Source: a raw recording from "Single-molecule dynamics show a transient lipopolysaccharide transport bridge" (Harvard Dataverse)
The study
The authors use single-molecule TIRF microscopy, which lights only the side of each cell next to the coverslip, to follow labelled subunits of the lipopolysaccharide (LPS) transport machine, LptA to LptE, in bacteria (inferred to be live Escherichia coli). These proteins carry LPS from the inner to the outer membrane.

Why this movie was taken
It is one of many tracking recordings of cells carrying an arabinose-inducible LptC-LptA fusion; this is an uninduced control. Yellow to white is fluorescently labelled LptB, the cytoplasmic ATPase of the inner-membrane complex (inferred from strain number; tag and dye unknown). Blue is cell bodies from one inverted phase-contrast still taken about 16 s earlier and repeated, so it cannot show change and may be offset. No stimulus is recorded. There are 150 frames, 0.10 s apart, 0 to 15.2 s, the start of a 41 s recording. The view is a spot-rich 30.7 µm crop at 0.080 µm per pixel, lightly smoothed, background-subtracted, with fixed contrast and no bleach or drift correction. Spots may vanish by bleaching, blinking or leaving the lit zone; some may be dye on the glass.

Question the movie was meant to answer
How do LptB spots behave over time in cells without induced fusion, for comparison with induced cells?

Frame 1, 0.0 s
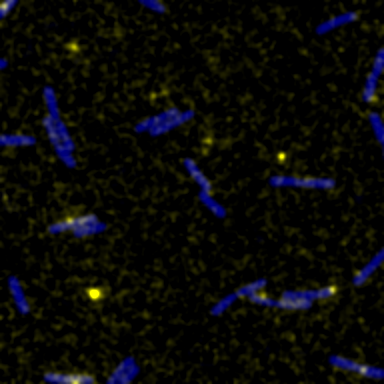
These rod-shaped bacteria, probably E. coli, must keep supplying their outer membrane with LPS, which is made at the inner membrane. From other work, a dimer of the cytoplasmic ATPase LptB sits beneath LptF and LptG. ATP binding and hydrolysis by LptB drive LPS out of the inner membrane, onto LptC and along a periplasmic bridge of LptA to LptD and LptE, which insert it into the outer surface. An LptB bound to a complete bridge should be held nearly still, because the bridge ties it to the outer membrane; an LptB in an unbridged complex should diffuse within the inner membrane, and any free LptB would move faster still through the cytoplasm. The recording asks how LptB moves without the induced LptC-LptA fusion.

At the start, few LptB molecules are resolved. Discrete spots lie at one cell's pole, along the sides of a few others and over the body of another, while several cells show only a faint haze, perhaps fast-moving LptB or autofluorescence, and many show no clear spot. The two brightest spots lie away from any cell outline and are probably dye on the glass. One frame cannot separate bridged from mobile LptB; persistence in place will be the test.

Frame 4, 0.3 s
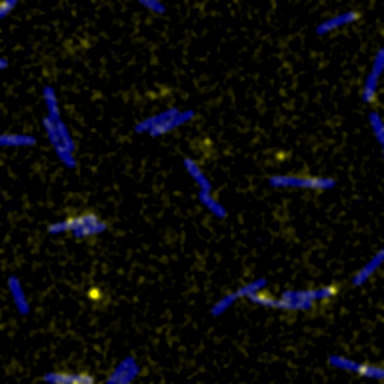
Some LptB molecules stay where they were for all 0.3 s. One is at the outer pole of the end cell in the lower chain, another beside the neighbouring cell junction, and a third partway along a separate cell. Free cytoplasmic LptB would probably cross much of a cell in this time and blur, so these are more likely membrane-associated, in LptB2FG complexes. That does not yet show a bridge: a slowly diffusing inner-membrane complex might move only 0.1–0.3 µm, close to what can be resolved here, and polar confinement would also limit its movement.

Other cell-associated signal is brief. A spot over the central cell pair is distinct only at 0.2 s, which could be a fast-moving LptB pausing, a blink or noise. Off-cell spots hold position, including the brightest, so drift is negligible; one dims and another is lost, as expected of dye on glass, and shows that fading alone need not mean LptB moved or unbound.

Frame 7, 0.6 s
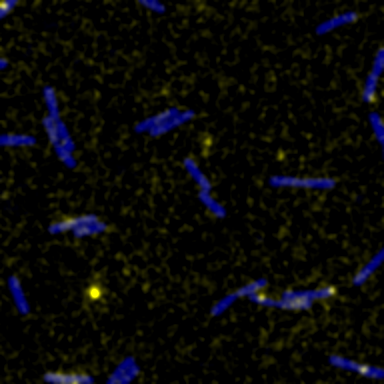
The same three LptB spots hold their places to 0.6 s, at the outer pole of the lower chain, beside the nearby cell junction and partway along the separate cell. Each stays within roughly 0.1 µm of where it was. Reported diffusion of inner-membrane proteins is about 0.01–0.1 µm²/s (PMC3485324); a complex at 0.05 µm²/s would typically move about 0.25 µm in 0.3 s and 0.35 µm in 0.6 s if it stayed free in two dimensions, less at a curved pole. This favours slow or tethered LptB a little more, as a bridge would produce, without proving it. The spot in the separate cell dims at 0.4 s and recovers in place, so brightness flickers without LptB leaving.

LptB on the flank of the left cell cluster is also held. Its spot is sharp at 0.4 s and falls by about a third by 0.6 s, becoming broader against the cell haze but remaining detectable at its site, so this is a dip rather than a loss. The patch in the lone cell at right fades more fully; bleaching, blinking, or faster motion that blurs LptB could each explain that.

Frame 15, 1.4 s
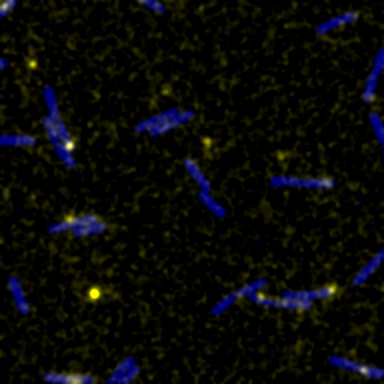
Slow or held LptB persists. The three earlier spots, at the chain's outer pole, beside its junction and in the separate cell, remain within about 0.2 µm of their places. Over the 1.4 s since the start, a freely diffusing membrane complex at 0.05 µm²/s would typically move about 0.5 µm, so these LptB molecules seem slower or confined. A native LptA bridge could hold them without the induced fusion, but polar confinement or dye stuck to the glass remains possible.

LptB on the left cluster's flank sharpens again at the same place by 0.9 s and remains detectable, so its dip at 0.6 s was reversible, probably dye flicker or a small movement in depth.

On the upper-left cluster's flank, a new spot appears at 1.3 s and brightens at 1.4 s, shifting less than 0.2 µm. LptB may have slowed on binding a membrane complex, entered the lit zone or recovered from a dark state. A spot also appears off the cells at 1.4 s, so appearance alone does not prove complex assembly.

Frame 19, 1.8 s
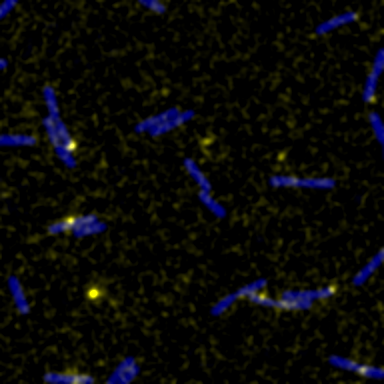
LptB on the upper-left cluster's flank probably stays at one site while its signal flickers. The spot is bright at 1.4–1.5 s, falls to a faint remnant at 1.6–1.7 s and brightens again at 1.8 s, all within about 0.2 µm. Dye blinking or movement in depth within the lit zone would explain this more simply than LptB unbinding and a second copy landing there, but partial dimming also allows two dyes, one blinking. The LptB dimer could carry both.

The three long-lived LptB spots again hold their places, and the left cluster's flank spot sharpens in place by 1.7 s. A polar spot in the cell at the right edge also lasts through 1.8 s, shifting no more than about 0.3 µm. Several cells thus carry slow or confined LptB without induction, compatible with native bridges but not specific to them.

In the lone cell at right, the signal near one pole is lost without a traceable path. The off-cell spot that appeared at 1.4 s is gone by 1.5 s.

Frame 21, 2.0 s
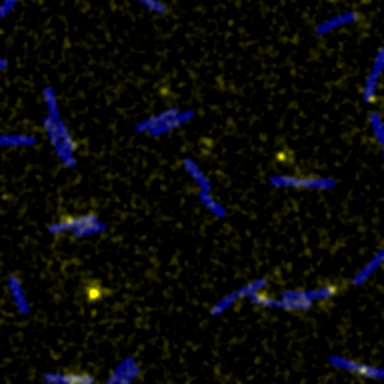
LptB on the upper-left cluster's flank goes dim again without leaving its site: it is bright at 1.8 s, weaker at 1.9 s and only a faint remnant at 2.0 s, with no shift beyond about 0.2 µm. This repeats the 1.5–1.7 s dip, so I still favour a blinking dye or small movements in depth over repeated unbinding and rebinding. Bleaching cannot be excluded until the signal returns.

The left cluster's flank spot also weakens in place, while diffuse signal strengthens over the cells beside it at 1.9–2.0 s. Fast-moving LptB, blurred within each exposure, could produce that haze, but nothing traces it to the fading spot, and its rise is close to the usual flicker.

The three long-lived LptB spots and the polar one at the right edge hold position, extending the evidence for slow or confined LptB without induction. An off-cell spot brightens in place at 2.0 s, showing that dye alone can vary this much.

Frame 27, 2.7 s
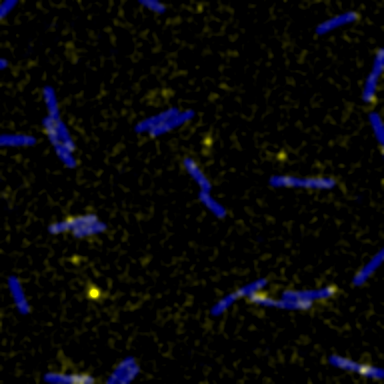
LptB on the upper-left cluster's flank was not bleached at 2.0 s: it shines brightly again at the same site at 2.1 s, which supports a blinking dye or small movements in depth. By 2.2 s it has gone, and it stays undetected through 2.7 s, its longest absence since it appeared. Bleaching, a longer dark state or departure could now explain the loss; no track leads away.

The left cluster's flank LptB also recovers, bright at 2.1 and 2.4 s and weak again by 2.7 s, always within about 0.2 µm. The three long-lived spots and the right-edge polar one hold their places despite flicker. Tethered or confined LptB therefore remains the best reading, though a native bridge is still unproven.

In the lone cell at right, haze is redistributed along the body from frame to frame, perhaps fast-moving LptB, but it is close to noise. A new spot about 3 µm from the left cluster at 2.6–2.7 s lies off the cells, so it is probably dye.

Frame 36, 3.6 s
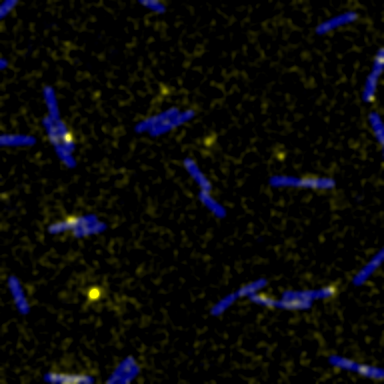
The LptB signal on the upper-left cluster's flank returns, so it was not permanently bleached at 2.2 s, unless this is a second molecule. It now also moves. The spot is bright at 2.8–3.0 s and lies about 0.3 µm further along the flank at 3.1 s. It is dimmer and 0.4 µm away, toward the cell interior, at 3.3 s, nearly lost at 3.5 s, and bright again near the 3.1 s site at 3.6 s. The brightest off-cell spot holds still throughout, so the cells' stage position did not shift. Steps of about 0.2 µm per 0.1 s weaken my blinking-at-one-site reading: an unbridged complex exploring a small patch of inner membrane now fits better than a rigid bridge, though two neighbouring molecules alternating in brightness could look the same.

In the right-edge cell, a second LptB spot appears about 3 µm from the polar one. A faint signal at 3.3 s lies about 0.5 µm from the place where a compact spot is bright by 3.6 s. LptB may have slowed and been captured there, or recovered from a dark state; the view cuts this cell, so the approach is uncertain.

The left cluster's flank LptB brightens at 2.9 and 3.6 s without moving, and LptB at the lower chain's pole, in the separate cell and at the right-edge pole also stays put. The junction LptB is weaker at 3.6 s but no broader. Slow and mobile LptB therefore probably coexist without induction.

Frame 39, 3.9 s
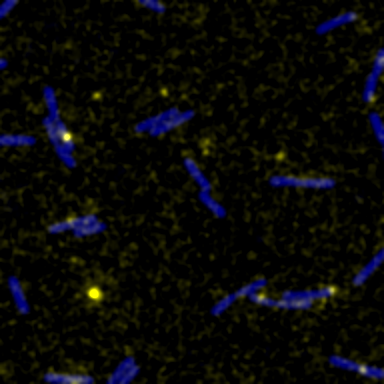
LptB on the upper-left cluster's flank now pauses: it stays bright for four consecutive frames, 3.6 to 3.9 s, within about 0.2 µm of their mean place. The earlier 0.3–0.4 µm excursions were therefore followed by at least 0.3 s of near-stillness. A complex exploring a small membrane patch and lingering at one site would do this, as might brief docking onto LptA. A pause this short does not separate docking from slow free diffusion, and two alternating molecules also remain possible.

The LptB that appeared in the right-edge cell stays at its new site through 3.9 s while dimming somewhat, so it is more than a one-frame flash. The junction LptB stays close to its earlier place and within its usual flicker. LptB at the chain's outer pole, in the separate cell and at the right-edge pole also holds position. The left cluster's flank LptB fades in place over 0.3 s, as in its previous reversible dips, so this is not yet evidence of release.

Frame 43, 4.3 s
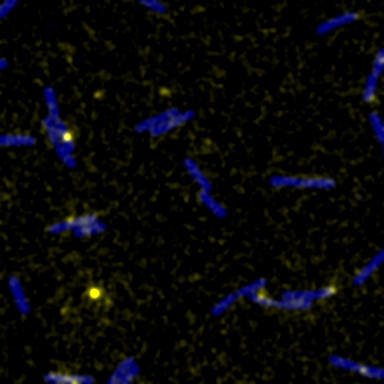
LptB on the upper-left cluster's flank stays put much longer than before: it is bright in all eight frames from 3.6 to 4.3 s, within about 0.2 µm. If this is the molecule that shifted 0.3–0.4 µm within 0.1–0.2 s around 3.1–3.3 s, continued motion at that pace would probably have carried it more than 0.5 µm in 0.7 s. I called the pause too short to separate docking from slow diffusion; its new length favours a switch to a held or confined state, as docking onto native LptA might cause. A second, immobile LptB at the same site remains possible.

The left cluster's flank LptB recovers in place, brightest at 4.1 s, so its last fade was again reversible. LptB at the lower chain's pole and junction, in the separate cell and at the right-edge pole still holds position. Haze over the upper cell of the central pair at 4.1 s is gone by 4.2 s, too brief to assign to mobile LptB.

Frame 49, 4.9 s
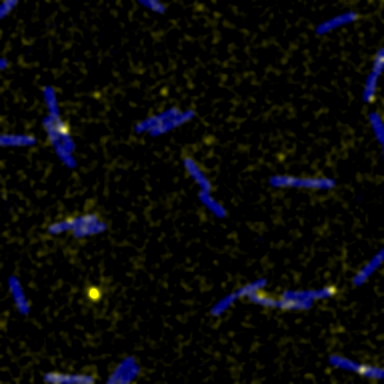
LptB on the upper-left cluster's flank appears to break free after a long hold. It stays within about 0.2 µm through 4.7 s, making at least 1.1 s of near-stillness since 3.6 s. It then lies about 0.4 µm along the cell by 4.8 s and roughly 0.6 µm from the held site by 4.9 s, dimmer and more spread out. The brightest off-cell dye does not shift, so this is not drift. The intermediate position favours one LptB moving over two molecules swapping brightness, and no permanently immobile copy is left visible at the old site. Such steps would suit an unbridged complex diffusing in the inner membrane. The hold could have been transient docking onto native LptA, with bridge loss freeing it, but another kind of trapping would look the same.

The left cluster's flank LptB keeps flickering in place, and LptB at the chain's pole, its junction, the separate cell and the right-edge pole still holds position. Held and mobile behaviour therefore continue side by side without induction.

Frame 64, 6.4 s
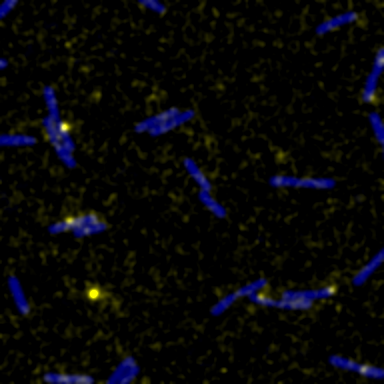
LptB on the upper-left cluster's flank is held again rather than wandering on: it is compact and bright in every sampled moment from 5.1 to 6.4 s, ending about 0.2 µm from its 4.9 s position. Free two-dimensional diffusion at 0.05 µm²/s would typically carry it about 0.55 µm in this time, although brief excursions could be missed. I described it as breaking free; a short relocation between two holding sites now fits better. An LptB2FGC complex losing one LptA bridge and docking onto another could do this, but trapping by the membrane or a crowded cell contact could too, as could a second LptB taking over.

The left cluster's flank LptB sharpens in place by 5.9 s. LptB at the chain's pole and junction and in the separate cell has now stayed near its sites for 6.4 s, over which the same free diffusion would typically cover about 1.1 µm. Slow membrane diffusion alone is therefore unlikely; native bridges, other confinement or dye stuck to the glass remain.

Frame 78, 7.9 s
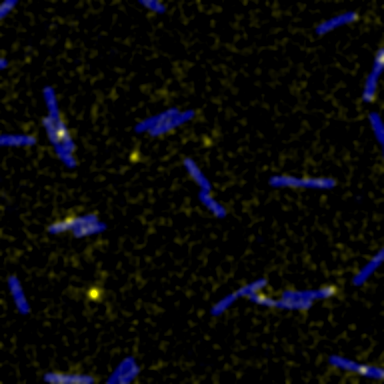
LptB on the upper-left cluster's flank loses its signal, reappears at the same site and then shifts. It is held through 6.7 s, is nearly gone by 6.9 s, and is undetected or at most a trace at 7.1–7.3 s. By 7.5 s it is bright again within about 0.1 µm of the old place and stays there to 7.7 s, so a dark dye on a still-held LptB is the simplest reading, though departure and recapture, or a new copy, would look alike. The spot then lies about 0.4 µm away at 7.8 s and 0.5 µm away at 7.9 s, toward the cell interior. Diffusion at 0.05 µm²/s would typically give 0.2 µm in that time, so this is a fast release, perhaps of an unbridged complex, or a second LptB taking over. Off-cell dye stays still, excluding drift.

The left cluster's flank LptB weakens around 7.1–7.3 s and recovers in place. LptB at the chain's pole, its junction and in the separate cell remains held. A new off-cell spot that rises from about 7.5 s and is clear by 7.9 s, probably dye, shows that arrivals need not mean Lpt assembly.

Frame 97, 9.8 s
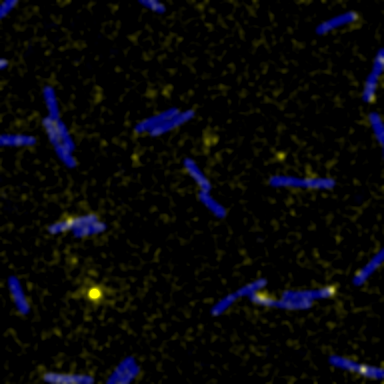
The upper-left cluster's flank carries at least two LptB copies, because two separate spots shine there at once. After the 7.9 s shift the first signal falls to a trace by 8.2 s. A spot then appears about 0.7 µm further along the flank by 8.4 s while a weaker one returns near the 7.9 s position, and at 8.6 s both are distinct, about 0.9 µm apart. That is far too wide for the two subunits of one LptB dimer, so these are two complexes, in one cell or in neighbours lying side by side. The second copy nears the first at 8.7–8.8 s and is last seen as a weak spot beside it at 9.1–9.2 s.

The brighter copy wanders. It is about 0.4 µm from its 7.9 s place, nearer the cell's edge, at 8.8 s, roughly 0.3 µm along the edge by 9.2 s and 0.4 µm back inward by 9.5 s, before only haze remains at 9.8 s. Steps of about 0.16 µm per 0.1 s match diffusion near 0.05 µm²/s, so an unbridged inner-membrane complex fits this phase better than one tethered by a bridge. With two copies present, identity across earlier dark gaps is uncertain. The final loss could be another dark state.

LptB on the left cluster's flank, at the chain's pole and junction, and in the separate cell stays within about 0.2 µm despite flicker. Held LptB thus still coexists with a mobile form without induction. An off-cell spot brightens and dims without moving, so the wandering is more than dye flicker.

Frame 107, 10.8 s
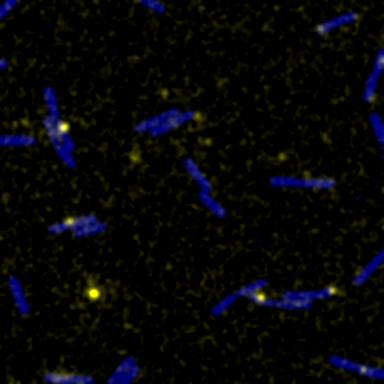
LptB signal returns to the upper-left cluster's flank after its longest absence since about 2.9 s, and it is mobile again. No distinct spot is visible there from 10.0 to 10.5 s. One then appears over the cell at 10.6 s and lies about 0.3 µm outward, at the cell's edge and much brighter, at 10.8 s. Typical diffusion at 0.05 µm²/s would give about 0.2 µm, so this step suits an unbridged complex moving in the inner membrane. With the track broken for at least 0.5 s, it may be either of the two copies seen around 8.6 s leaving a dark state or re-entering the lit zone, or a new LptB.

LptB at the chain's pole and in the separate cell stays put. The junction signal, weaker at 9.8 s, is bright and compact by 10.8 s, and the left cluster's flank signal flickers around one site. Held LptB therefore still accompanies a mobile form without induction. A spot just beyond one pole of the upper central pair switches on abruptly at 10.4 s and persists to 10.8 s; it could be polar LptB if the outline is offset, or dye.

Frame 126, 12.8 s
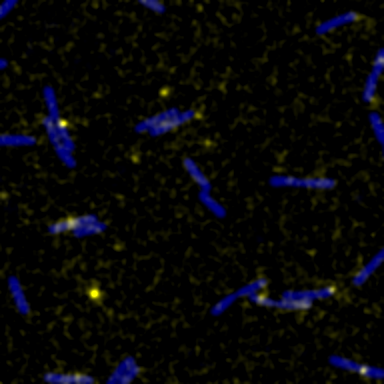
LptB on the upper-left cluster's flank keeps moving, but within a small patch rather than wandering off. From its 10.8 s site it lies about 0.4 µm away, toward the cell interior, at 11.1 s and has come most of the way back by 11.4 s. Steps average about 0.2 µm per 0.1 s, yet net displacement hardly grows, as expected of confined movement. Apart from weak traces it is lost around 11.9–12.2 s, then bright at one site at 12.4 and 12.8 s, only about 0.3 µm from where it began. Free diffusion at 0.05 µm²/s would typically give 0.6 µm in 2 s. If this is one molecule, its repeated returns favour confinement: perhaps an unbridged complex in a membrane corral or at a cell contact, or brief docking onto nearby LptA. Since two copies were visible on this flank around 8.6 s, a second one landing after the dark gap is equally possible.

LptB at the chain's pole and in the separate cell remains held. The right-edge polar LptB nearly vanishes around 12.1 s and is back in place by 12.6 s, a deep but reversible dip. The junction signal dims in place by 12.8 s, and the left cluster's flank signal broadens, both within their earlier flicker. The spot beyond the central pair's pole persists, so it is no brief arrival, but polar LptB and dye remain unseparated.

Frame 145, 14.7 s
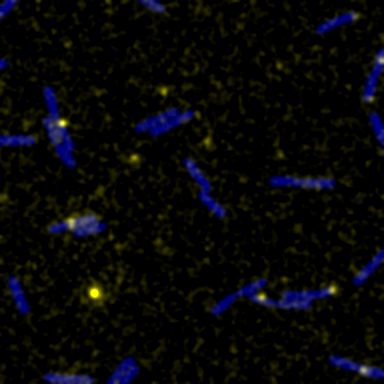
The upper-left cluster's flank again shows held and mobile LptB side by side. One LptB is detected at every sampled moment from 12.4 to 14.7 s within about 0.2 µm, dimming around 13.4 s and recovering in place. Free diffusion at 0.05 µm²/s would typically carry it about 0.7 µm in that time, and its frame-to-frame jitter, about 0.06 µm, is no larger than that of other held spots. This is its longest stay without a sampled dark gap.

At 13.2 s a second LptB shines just as brightly about 1 µm further along the flank, with only faint hints nearer the held one just before and after, so it is probably a fast-moving or briefly lit copy. Native LptA could dock one complex while another roams unbridged, but non-specific trapping could look alike.

LptB on the left cluster's flank dims at 13.7 s and recovers in place, while haze shifts toward the neighbouring cells by 14.1 s and is strong there at 14.7 s. Mobile LptB could cause this, though no track shows a transfer. The junction LptB is compact, and LptB at the chain's pole and in the separate cell remains held. The signal beyond the central pair's pole fades by 14.7 s, which does not separate LptB from dye. Without induction, then, most persistent LptB stays put, and one flank carries more than one copy.

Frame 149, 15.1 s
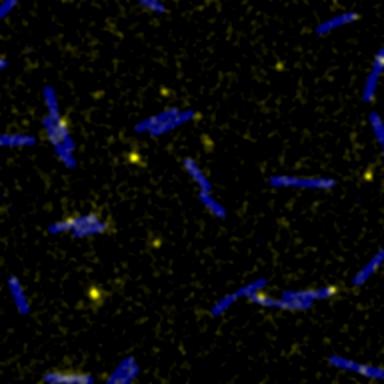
LptB on the upper-left cluster's flank remains held: it dims after 14.8 s but stays within about 0.2 µm, extending this hold to about 2.7 s, when free diffusion at 0.05 µm²/s would typically give about 0.7 µm. An inner-membrane complex docked on native LptA would behave this way, though other trapping remains possible, and the dimming is no more evidence of release than earlier reversible dips.

LptB on the left cluster's flank, at the chain's pole and junction, and in the separate cell also stays put, the last dimming in place by 15.1 s. At the right-edge pole LptB falls to less than half its usual brightness by 15.1 s, resembling its reversible dip near 12 s, while the other spot in that cell, present since 3.6 s, remains bright. The haze over the cells beside the left cluster weakens and partly returns, so its strength at 14.7 s was probably flicker rather than mobile LptB arriving. The signal beyond the central pair's pole is back at its site by 14.9 s, so its fade was not a lasting loss.

Over this 15 s, uninduced cells thus show mostly held LptB, with one flank carrying both held and moving copies. Native bridges could explain the holding but remain unproven, because dye off the cells also holds still and flickers; one such spot flashes at 15.1 s where it last shone around 4.7 s.

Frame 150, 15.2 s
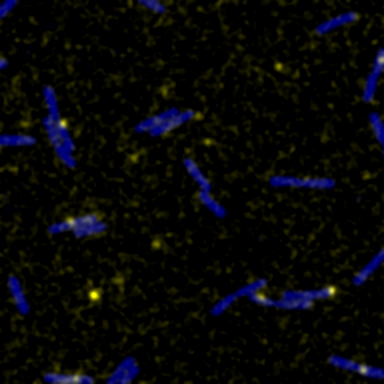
LptB on the upper-left cluster's flank stays held for another 0.1 s, within about 0.1 µm of its 15.1 s position and slightly clearer against the cells, whose haze weakens. Its last dimming was therefore not a release. LptB in the separate cell brightens again in place, so its fade at 15.1 s was also reversible. LptB on the left cluster's flank and at the chain's pole does not move, and the junction signal weakens within its usual range. The right-edge polar LptB has now faded to near background; because it recovered from a similar dip around 12 s, bleaching, release and another dark state cannot be told apart. The second spot in that cell stays bright.

Off the cells, one bright dye spot falls nearly to background and another to less than half its brightness in this one step while the brightest persists, showing how abruptly signal can be lost without any Lpt complex coming apart.

My description "mostly held LptB" needs a limit: it covers the resolved spots only, because fast-moving LptB blurs into haze and is undercounted. A comparison with induced cells would need many tracks, and native bridges remain one possible cause of the holding.

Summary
In these bacteria LptB, the cytoplasmic ATPase, powers LPS extraction from the inner membrane through LptF and LptG. From other work, LPS then crosses an LptC–LptA bridge to LptD and LptE in the outer membrane, so bridged LptB should hardly move.

From 0 to 15.2 s, LptB spots at the lower chain's pole, at its junction, in the separate cell and on the left cluster's flank flicker but stay near their sites, mostly within 0.1 µm. Unconfined diffusion at an assumed 0.05 µm²/s would cover about 1.7 µm. A further spot appears in the right-edge cell at about 3.5 s and stays. That cell's polar LptB is held until late, with a deep dip at 12.1 s, and is near background at 15.2 s.

On the upper-left cluster's flank, LptB appears at 1.3 s and alternates between holding (3.6–4.7, 5.0–6.7, 12.4–15.2 s) and moving (2.8–3.6, 4.7–4.9, 7.7–9.5, 10.6–11.7 s), with dark gaps. Steps average roughly 0.2 µm per 0.1 s while it moves and 0.05 µm while held. Two spots shine at once at 8.6 s, 0.9 µm apart, and at 13.2 s, 1 µm apart, so at least two copies share this flank. Haze in some cells may be faster LptB.

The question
The movie answers this partly. Without induced fusion, most resolved LptB spots stay within about 0.2 µm while flickering; compare 0.0, 4.3, 10.8 and 15.2 s in the separate cell and lower chain. One flank also shows movement, most traceably at 4.7–4.9 s and 8.8–9.5 s. There it amounts to roughly 0.06–0.13 µm²/s in its moving phases, near the top of the 0.01–0.1 µm²/s reported for inner-membrane proteins (PMC3485324). Held and mobile LptB therefore appear to coexist.

The movie does not show that native bridges cause the holding: off-cell spots, probably dye, also stay still, and poles confine movement. Fast LptB is undercounted, and bleaching and blinking prevent lifetime estimates. Without a matched induced recording and many tracks, it cannot show what the fusion changes.

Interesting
1. The upper-left flank's LptB occupies different holding sites: those at about 2, 4.3 and 15.2 s span roughly 2 µm. Two simultaneous spots show that several copies, perhaps in adjacent cells, contribute, although the step at 4.7–4.9 s looks like one complex relocating. Confidence in separate sites and in more than one copy is high, in hopping by one molecule low. Test: sparser, photostable labelling with cell-by-cell tracking, with and without LptA depletion.

2. Held LptB recurs near poles: the lower chain's end, the right-edge cell until late, and, dimly throughout, the upper-right cell. Poles might retain complexes, or merely limit visible movement. Confidence is low, given few cells and possible outline offset. Test: map many spots against simulated diffusion on rod-shaped cells, with a pole-age marker.

3. Cells differ: the left cluster carries haze and a held spot, while the lower-left cell shows no clear spot at any time. LptB abundance, labelling, autofluorescence or distance from the glass may vary. Confidence in the difference is moderate, in its cause low. Test: image unlabelled controls and quantify total LptB per cell.

